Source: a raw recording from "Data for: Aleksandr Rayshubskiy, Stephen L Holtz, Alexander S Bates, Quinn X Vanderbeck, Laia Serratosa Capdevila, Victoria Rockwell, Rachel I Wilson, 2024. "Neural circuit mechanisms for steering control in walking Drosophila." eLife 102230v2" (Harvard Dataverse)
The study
The deposit holds 177 volumetric two-photon trials of the central complex in living Drosophila, inferred to be tethered on a ball, from four experimental and four control flies. File names suggest pump puffs (presumably ATP) meant to activate P-EN1 neurons through P2X2 while E-PG compass neurons are imaged.

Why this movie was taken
It is one of the control trials, inferred to carry the P2X2 transgene without a P-EN1 driver. No puff is logged; puff times are unknown. Top: green is channel 1 (inferred GCaMP6f in E-PG neurons, 60D05), magenta is the red detector (source unknown). Bottom: green dF/F of the same field, black-red-yellow-white for 0 to 1.5; F is each pixel's 20th percentile, divisor floored in dim areas. 250 frames, 0.2421 s each, 0 to 60.5 s. Each frame averages 3 volumes of 16 planes (nominal 6 µm step), so depths overlap. Smoothed, no motion correction: brain movement can change dF/F, and scattered mottling may be noise. The neuropil is not named; orientation and scale are unknown. Walking is not shown.

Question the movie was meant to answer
In a control fly with no logged puff, does the green signal change over the minute, and if so where and when?

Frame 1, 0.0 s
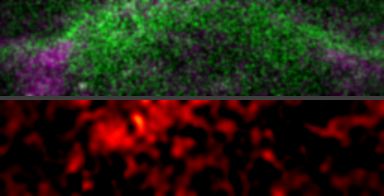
E-PG neurons are the fly's compass cells. In other work, each takes input in one wedge of the ellipsoid body and sends an axon to the protocerebral bridge, where it drives P-EN neurons [PMC5440168, PMC9477501]. P-EN1 cells combine heading with turning signals and project back to the ellipsoid body with an offset, so they push the E-PG activity bump around as the fly turns, while inhibition keeps it compact. ATP opens P2X2, a cation channel flies normally lack, so a puff should excite P-EN1 cells only where a driver expresses it. This control presumably lacks that driver, and no puff is logged, so any change here should reflect the compass's own activity, sensory or walking input, or brain movement.

The E-PG processes, inferred from GCaMP6f, form a broad, continuous arch around a dim centre, without the separate glomeruli of a bridge. That fits an ellipsoid body ring seen obliquely and cut off at its lower side, although the neuropil is unconfirmed. Calcium already appears uneven: dF/F is raised moderately across one shoulder of the arch, on the side with the stronger red-detector patch, and weaker and patchier along the other. That is probably a local group of more active E-PG neurites, perhaps part of a bump. The small, brightest spot beside a dark gap could instead be tissue displacement or noise, and one frame cannot show whether the activity moves.

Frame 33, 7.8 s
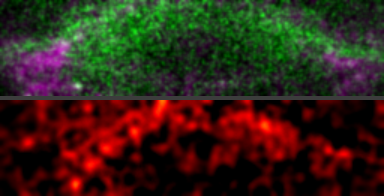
The E-PG bump is weak and unsettled, apart from one brief burst of calcium entry on the shoulder beside the stronger red-detector patch. The moderate activity seen there at the start leans toward the arch's crest by 1.7 s and is barely detectable at 2.7 s. It returns to the shoulder from about 3.2 s, reaches a dF/F of about 1 along the shoulder and up toward the crest at 5.1 to 5.3 s, then shrinks back down the shoulder by 6.1 s and is largely gone by 6.6 s. GCaMP6f clears within about a second in other work, so the neurons probably stopped firing soon after the peak. The small bright spot barely shifts, which makes brain movement an unlikely cause.

By 7.8 s weak activity runs from this shoulder over the crest to the opposite shoulder. A weak bump may be crossing the crest as the fly turns, or overall drive may have changed; at this strength the two cannot be separated. With no puff logged and presumably no P-EN1 driver, spontaneous or walking-related compass input is the likelier source. A bridge would normally carry a bump in each half, so the one-sided burst favours an ellipsoid body.

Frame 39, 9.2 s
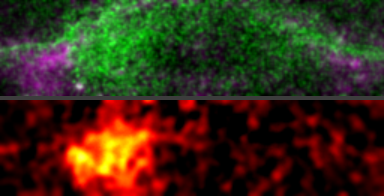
The same shoulder's E-PG neurites become active again, slightly more strongly than at 5.1 s, and this time the activity clearly travels. The opposite shoulder fades first, leaving only weak calcium near the arch's crest at 8.3 s. Activity then strengthens on the crest side of the shoulder at 8.5 to 8.7 s and extends down it at 9.0 s. By 9.2 s it is a compact patch beside the red-detector region, with dF/F just above 1 in places. The raw GCaMP6f signal brightens there too, while the red patch and small bright spot stay nearly in place, so brain movement is unlikely to explain it.

This ordered shift fits a compass bump moving between neighbouring E-PG groups, probably as the fly turns and its own P-EN cells push the bump, with inhibition keeping other groups quiet. Successive local bursts could look similar. A single one-sided patch arriving over the crest fits a tilted ellipsoid body better than a bridge.

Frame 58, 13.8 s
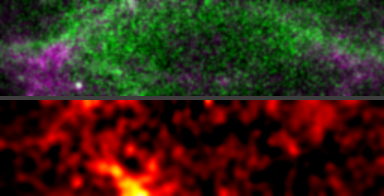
The E-PG compass holds nearly one position for about 4 s, then its activity slides to the arch's lower margin over about a second. From 9.2 s the shoulder's activity strengthens almost in place, with its core first reaching 1.5 dF/F at 9.7 s, and it leans slowly toward the crest up to its maximum at 12.9 s, while the rest of the arch stays quiet. In other work, E-PG cells exciting their neighbours while driving broad inhibition can keep such a bump stable when the fly is not moving [PMC12321575]; here, the fly was probably turning little.

The drift then reverses. At 13.1 to 13.4 s the shoulder weakens while the lower margin stays active; by 13.8 s the shoulder has almost emptied, leaving a smaller active patch at the lower margin, near 1 dF/F. This graded order fits a bump passing to neighbouring E-PG groups and partly out of view, as GCaMP6f clears in those left behind.

Thin strands flanking the arch brighten and fade with the shoulder, so they are probably neurites of E-PG cells sharing in its activity. Faint rims along the upper edge at 13.6 to 13.8 s suggest slight brain movement, which may exaggerate the final drop.

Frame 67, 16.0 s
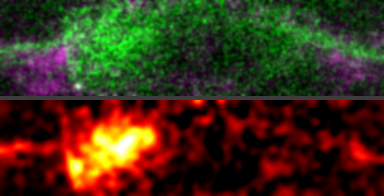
The compass activity weakens briefly at the lower margin, then climbs back onto the same shoulder. The patch at the arch's lower margin persists at 14.1 to 14.3 s and is only a weak residue by 14.6 s. Moderate calcium reappears on the lower shoulder from 14.8 s; at 15.3 to 15.6 s it spans both the lower margin and the shoulder, and by 15.8 to 16.0 s the shoulder leads, reaching 1.5 dF/F while the lower margin fades. Raw GCaMP6f brightens there too while the small bright spot stays put, so renewed firing is the likelier explanation for the rise.

The bump therefore seems to return the way it left, having probably slipped partly beyond the lower edge of view in a small turn and back. In other work, bump amplitude also grows with turning speed [PMC5440168], so weaker drive could have contributed to the dim interval. No activity is seen travelling from the opposite shoulder.

Thin arcs along both upper rims at 14.1 s suggest some tissue displacement, which may deepen the dip. The strand beside the red-detector patch brightens again at 16.0 s along with the shoulder, as expected if it carries neurites of the same cells.

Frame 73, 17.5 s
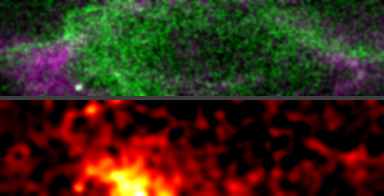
The compass bump probably moves from the shoulder to a neighbouring group of E-PG neurites at the arch's lower margin. The shoulder stays strongly active to 16.5 s. At 16.8 s its active core narrows and reaches downward; by 17.0 s the shoulder has largely faded while the lower group remains active, and that group strengthens through 17.5 s, to about 1.5 dF/F at the edge of view. Raw GCaMP6f shifts the same way while the small bright spot stays nearly fixed, so the whole tissue sliding down cannot explain it.

In other work, P-EN input during a turn excites E-PG neurons ahead of the bump while inhibition silences those behind. That would fit this handover, although the fly's turning is not shown. It repeats the shoulder-to-margin slide of 13.1 to 13.8 s. The patch meets the edge of view, so the bump may continue beyond it, which strengthens that explanation for the earlier dropout.

The flanking strand fades as the shoulder dims, as expected if it carries neurites of the same cells. The red-detector patch's border softens too, so slight movement may exaggerate the speed of the fall.

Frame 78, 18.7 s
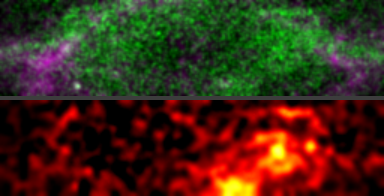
The compass bump probably sweeps along the arch's lower margin to the opposite shoulder. The first lower group of E-PG neurites stays strongly active to 18.0 s. At 18.2 s a second, weaker focus appears further along that margin, and by 18.5 s both are moderate. At 18.7 s the first has emptied, while the second and the opposite shoulder are strongly active. Raw GCaMP6f brightens on that shoulder too, with the small bright spot nearly fixed, so brain movement cannot easily explain the exchange.

This continues the earlier path from crest to shoulder to lower margin, as expected if E-PG groups form a ring, and it favours a tilted ellipsoid body over a bridge. A fast turn, with P-EN input recruiting successive groups, is the likely drive. The last step is abrupt, and the dimming and overlapping foci at 18.5 s could also mean a jump, or a bump partly below view. The thin arcs along the upper rims are probably displacement.

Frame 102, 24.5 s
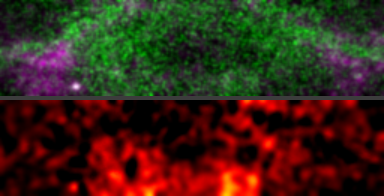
The compass bump probably settles on the opposite shoulder, weakens there, then swings back and forth between that shoulder and the lower margin. By 19.7 s the E-PG neurites on this shoulder reach 1.5 dF/F and the lower group has largely faded, completing the earlier handover. The activity then shrinks almost in place through 21.6 s, as expected if drive falls, perhaps during slower walking, rather than if the bump moves.

The shoulder flares at 21.9 s, the second lower focus leads at 22.1 to 22.6 s, and the shoulder recovers strongly from 23.0 to 24.0 s. At 24.3 s it has dropped to a third of that strength while both lower foci rise; by 24.5 s it has emptied, while moderate activity spans both lower foci and reaches weakly toward the first shoulder. This reversal between the same neighbours supports a path along a ring, and would fit small left-right turns transmitted by P-EN cells. The last outward swing reaches far in half a second, so a fast turn or a spread of activity are both possible. The small bright spot barely shifts, so in-plane movement is an unlikely cause, although depth shifts could contribute.

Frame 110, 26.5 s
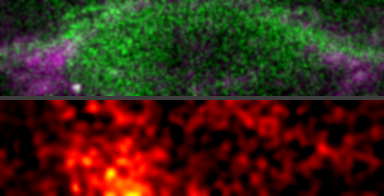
The compass bump first settles on the second lower group of E-PG neurites, then sweeps along the lower margin to the first side. The first lower group fades by 24.8 s, while the second strengthens to about 1.2 dF/F by 25.3 s. At 25.8 s the second still leads, with a branch of activity reaching up toward the opposite shoulder, while the first lower group begins to rise. At 26.0 s the first lower group leads and the second is half as strong as at 25.3 s; at 26.2 to 26.5 s activity spreads from the first lower group up onto the first shoulder, reaching about 1 dF/F, as the other side empties.

Raw GCaMP6f brightens there too while the small bright spot stays nearly fixed, so in-plane movement is an unlikely cause. The exchange takes about three-quarters of a second and passes through the neighbours in order, so a turn, with P-EN input recruiting E-PG groups ahead of the bump and inhibition silencing those behind, is the likely drive. It reverses the sweep of 16.5 to 18.7 s, as expected if the groups form a ring. For a moment both lower groups are active at similar strength, so competition between neighbours could also contribute, and part of the passage probably lies below view.

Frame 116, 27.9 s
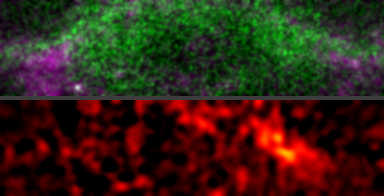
The first side's E-PG neurons lose their dominance, and the compass goes through about a second of weak, divided activity before the opposite shoulder takes over. The lower group's calcium drops sharply by 26.7 s, then lingers at a moderate level across that group and its shoulder to 27.7 s, while weaker, flickering activity appears on the opposite shoulder. At 27.7 s small patches appear on the crest; at 27.9 s the first side is nearly empty, and activity runs from the crest down the opposite shoulder, reaching about 0.9 dF/F, with raw GCaMP6f brightening there too.

The lower margin stays quiet while the crest is lit, so the bump could have passed over the crest, completing a circuit begun on this shoulder before 24.5 s. Two weak foci followed by one winner would equally fit competing E-PG groups settled by shared inhibition; the activity is too weak to choose. Whether walking, turning or a visual cue tipped the balance is unknown.

The small bright spot barely shifts, but the red patch on the winning side changes shape at 27.9 s, so a depth shift may exaggerate the final step.

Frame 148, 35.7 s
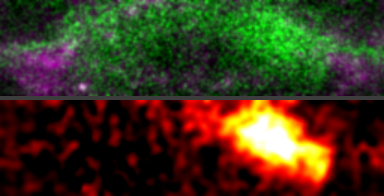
The opposite shoulder's E-PG neurons win the contest, then the bump slips to the neighbouring lower group, nearly falls silent there, and returns to the shoulder far more strongly. From 28.4 to 29.6 s activity exceeds 1 dF/F along the shoulder and reaches onto the crest; it weakens by 30.6 s, then recovers on the shoulder alone to about 1.4 at 31.3 s. By 31.8 s it has shifted to the second lower group at moderate strength, and it fades there to a weak residue until 34.7 s. At 35.0 s the shoulder leads again, and from 35.5 to 35.7 s a broad patch reaches 1.5 dF/F or more, with raw GCaMP6f more than doubling.

The slow drift from crest to shoulder to lower margin fits a bump turned a short way along the ring. The one-sided residue suggests the compass kept a faint memory of heading while its drive fell, perhaps as the fly paused; a turn back with renewed walking and recurrent excitation could then have rebuilt the bump next to that residue. A bump partly outside the imaged depths could look similar.

The small bright spot drifts only slightly, too little to explain this rise. An unlogged puff cannot be excluded, but without a P-EN1 driver it should not excite those cells, and comparable surges occurred earlier.

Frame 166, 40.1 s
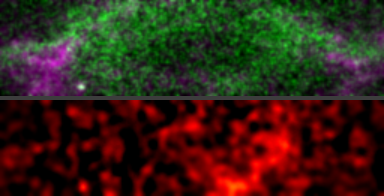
The E-PG compass mostly keeps its position while its strength varies, then begins to lose that position. The opposite shoulder's surge drops by half by 36.4 s, when weaker activity also spreads toward the lower margin. The same shoulder then recovers to just above 1 dF/F at 36.9 to 37.9 s, weakens at 38.6 s, and flares to about 1.5 at 39.1 to 39.6 s, with the other side staying near background throughout. This suggests a remembered heading with fluctuating drive, as changes in walking or turning speed might produce; in other work, bump amplitude grows with turning speed while its width changes little [PMC5440168].

By 40.1 s the shoulder is weak, and a modest focus appears at the lower margin, probably the second lower group. The bump may be starting the shoulder-to-margin shift seen earlier, but one weak frame cannot establish that.

The small bright spot barely moves, so in-plane displacement cannot explain these swings, though the red patch on this side changes shape and depth shifts may contribute.

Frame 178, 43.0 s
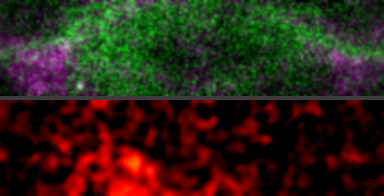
The compass bump first wavers on the opposite side, then the first side's E-PG neurons take over. The shift toward the lower margin suggested at 40.1 s does not hold: the opposite shoulder leads at 40.6 s, the second lower group at 41.1 s, and by 41.5 to 42.0 s that margin has emptied while moderate, broken calcium spans the shoulder and crest. This would fit small turns back and forth around a weakly driven heading, or unstable competition between neighbouring groups.

At 42.5 to 42.8 s most of the arch is quiet except the second lower group, with the first lower group just beginning to rise. At 43.0 s the first lower group and adjoining shoulder reach about 0.7 dF/F, and the opposite side is almost silent. The order fits a quick passage along the lower margin, probably a turn relayed by P-EN cells, though a jump remains possible at this weak level. Raw GCaMP6f brightens there and the small bright spot holds still, so in-plane movement is unlikely; the red-detector patch becomes more diffuse, so a depth shift may contribute.

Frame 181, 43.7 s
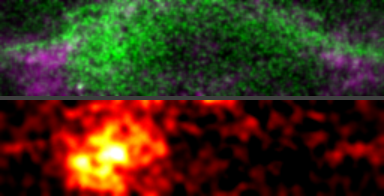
The E-PG neurons on the first side consolidate the takeover into a strong, single compass bump. At 43.0 s their activity is concentrated at the lower margin; by 43.2 s it reaches up onto the shoulder at about 1 dF/F, holds there at 43.5 s, and by 43.7 s its core reaches 1.5. The rest of the arch stays near background, apart from weak calcium on the far flank. Continued growth over 0.7 s suggests sustained firing, with recurrent excitation strengthening the winning group while inhibition keeps rivals quiet.

The upward spread continues the order from second lower group to first lower group to shoulder, reversing the path seen at 16.5 to 18.7 s. This favours passage along a ring over a jump, probably during a turn, although walking is not shown.

Raw GCaMP6f brightens on the shoulder while the small bright spot stays put, so in-plane movement cannot explain the rise. The flanking strand brightens with the shoulder, as in its earlier bouts, so it probably carries neurites of the same cells; the red-detector patch changes shape, so a small depth shift may still add to the rise.

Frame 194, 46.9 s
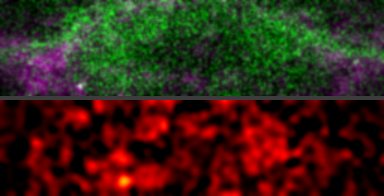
The first side's E-PG bump peaks, then collapses largely in place, leaving the compass weak and divided. At 44.2 s its activity fills the shoulder and lower margin, mostly above 1 dF/F. It falls at 44.7 s, mainly from the upper shoulder, partly recovers to about 1 at 45.2 s, and is reduced to broken, moderate calcium by 45.9 s.

No neighbouring group brightens as it fades, so a loss of drive, perhaps from slower walking, fits better than a turn carrying the bump away. The fast last step is compatible with GCaMP6f clearing after firing drops. At 46.4 s a faint residue still favours the first side; by 46.9 s a weak, coherent patch has appeared on the opposite shoulder while the first lower group keeps a small focus. This resembles the divided state before the 27.9 s switch, when inhibition may have been too weakly engaged to pick a winner, but no takeover is established yet.

Raw GCaMP6f dims too and the small bright spot stays put, making in-plane movement unlikely; a depth shift may contribute to the 44.7 s dip.

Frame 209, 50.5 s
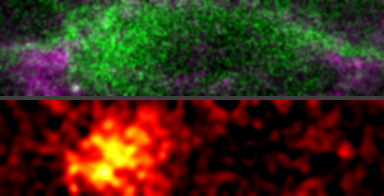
The opposite shoulder's E-PG neurons win only briefly, the compass falls nearly silent, and then the first side rebuilds a strong bump. At 47.4 to 47.6 s the opposite shoulder is moderately active while the first side empties. From 47.9 to 48.6 s weak calcium lies toward the crest, then only scattered signal remains at 49.1 s, with the first lower group slightly favoured by 49.3 s. That group becomes coherent at 49.6 to 50.1 s, and by 50.5 s activity fills it and the shoulder, to about 1.2 dF/F at its core, while the opposite side is near background.

Growth from lower margin to shoulder repeats the 43.0 to 43.7 s order, perhaps because recurrent excitation recruits neighbours as drive returns, possibly with walking or a turn. Unlike the 35.7 s rebuild, this one does not start beside the last clear winner. A weak bump may have kept moving over the crest while almost invisible, residual activity may not reliably hold heading, or the bump may have entered from below view.

Raw GCaMP6f brightens broadly while the small bright spot barely moves, so in-plane movement cannot explain the surge.

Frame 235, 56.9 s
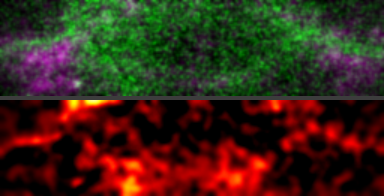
The compass holds one position for about 6 s, the longest stable bump on the first side, then slides off it within about half a second. The first shoulder's E-PG neurons strengthen almost in place, with their core reaching 1.5 dF/F at 52.7 to 53.7 s. They weaken at 54.7 to 54.9 s, then recover at the same place by 55.9 s, while the rest of the arch stays near background. A steady heading with fluctuating drive would fit, with recurrent excitation and broad inhibition keeping the same group dominant.

At 56.6 s the shoulder halves while the first lower group brightens to about 1.5; by 56.9 s that shoulder has emptied, and moderate calcium spans both lower groups, much as at 24.5 s. This order fits a bump moving along the lower margin again, probably in a turn.

Some tissue movement accompanies it: a sharp rim appears along the arch's upper edge, the small bright spot rises slightly and the red-detector patch softens. The spot moves up while the activity moves down, so an in-plane shift cannot explain the exchange, though a depth shift may speed the fall.

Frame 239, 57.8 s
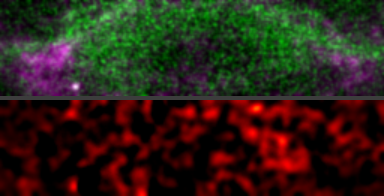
The compass bump probably continues along the lower margin but loses strength, leaving only a hint of activity on the opposite shoulder. At 57.1 s the first lower group of E-PG neurites has largely emptied while the second stays moderately active, which supports the earlier suggestion of movement along that margin. By 57.3 s the calcium is weak and scattered, and at 57.6 s no group clearly leads. At 57.8 s a modest, coherent patch appears on the opposite shoulder, around 0.5 dF/F.

This order matches the path at 16.5 to 18.7 s, as expected if P-EN input pushes the bump around a ring during a turn. The quiet gap, however, equally fits a bump that collapsed as drive fell, with an unrelated group starting up afterward; one weak frame cannot decide.

The sharp upper rim vanishes by 57.1 s and the small bright spot then sharpens, so tissue returning from a displacement, including in depth, probably exaggerates the first drop.

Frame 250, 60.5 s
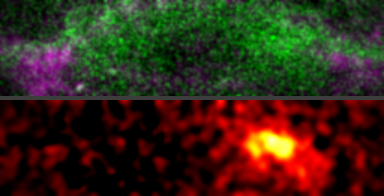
The E-PG compass wavers on the opposite side, then rebuilds a strong bump on that shoulder. The weak patch of 57.8 s is not yet a takeover: by 58.3 s the second lower group leads faintly, and both groups share weak calcium to 59.3 s. At 59.5 s that lower group reaches about 0.8 dF/F, at 60.0 s activity links it to the shoulder, and by 60.5 s the shoulder's core exceeds 1 while the lower group fades. The first side stays near background.

This repeats the margin-to-shoulder order of 18.2 to 19.7 s, favouring passage along a ring, probably with P-EN input shifting the bump and returning drive, perhaps from walking, amplifying it. Raw GCaMP6f brightens locally; the small bright spot shifts slightly and dims, so a depth change may exaggerate the last step.

Across the minute, then, this control's compass activity repeatedly moved, collapsed and rebuilt without a logged puff, so similar surges elsewhere need not reflect P-EN1 activation.

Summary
E-PG neurons encode heading as a local bump of activity. In other work, E-PG cells excite their neighbours and drive broad inhibition, which keeps the bump compact, while P-EN cells shift it during turns [PMC12321575, PMC5440168]. Here GCaMP6f, presumably in E-PG neurites, mostly shows one dominant active group that moves along an arch and its lower margin, which fits a tilted ellipsoid body better than a bridge.

The first shoulder (beside the stronger red-detector patch) burst at 5.1 s, then received activity from the crest and held a bump from 9.2 to 13.1 s. Activity slid to the lower margin by 13.8 s, climbed back by 16.0 s, and moved again to the lower margin by 17.5 s and the opposite shoulder by 18.7 s. It swung back and forth, swept along the lower margin to the first side at 25.5 to 26.5 s, and reappeared on the opposite shoulder at 27.9 s. It shifted to the second lower group by 31.8 s, nearly fell silent, and surged on the shoulder at 35.5 to 35.7 s. The first side took over at 43.0 s, collapsed by 45.9 s, rebuilt at 50.5 s and held for about 6 s. The opposite shoulder was strongly active again at 60.5 s. Turning and changing walking drive are probable causes, but walking is not shown.

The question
Yes, the green signal changes repeatedly, mainly on the two shoulders and the lower margin between them, with weaker activity on the crest. The movie answers where and when clearly, but why only partly. The first lower group is strongly active at 17.5 s, the opposite shoulder moderately at 27.9 s and strongly at 60.5 s; at 46.9 s activity is weak and divided. Raw GCaMP6f shifts with dF/F, roughly doubling where the bump sits, while the small bright spot moves little, so in-plane movement cannot explain the main exchanges. Depth shifts may exaggerate fast drops, notably at 13.8 and 56.9 s. Two other trials of this fly without logged puffs show the same kind of wandering activity, so it is not peculiar to this minute. The movie cannot exclude an unlogged puff or connect activity to walking, and it cannot measure how control flies respond to puffs.

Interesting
1. Bump strength and position vary separately. The opposite shoulder weakened and recovered nearly in place between 35.7 and 39.6 s, and the first shoulder did so between 53.7 and 55.9 s, suggesting that drive can change while heading is held. Moderately sure; depth shifts could contribute. Test by recording walking speed with a motion-corrected, activity-independent reference.

2. Near-silence does not always preserve position. The 35.7 s surge rebuilt beside the lower group that had kept a weak residue, but the first side, not the last winner, rebuilt at 50.5 s after weak activity had drifted toward the crest. A faint bump may keep moving, heading memory may fail when activity is too weak, or the bump may have been out of view. Low confidence. Test by imaging the full ring in darkness and comparing the heading before and after pauses.

3. Most exchanges pass through neighbours in order, in both directions along the lower margin (16.5 to 18.7 s, 25.5 to 26.5 s, 42.5 to 43.7 s). The 27.9 s exchange is the least clear: two weak foci came first, but the crest was also lit, so it could be a jump between competing groups or a quick passage over the crest. Moderate confidence in the ordered path, low in any jump. Test with faster imaging of the whole ring and fly rotation data, then by weakening ring-neuron inhibition.

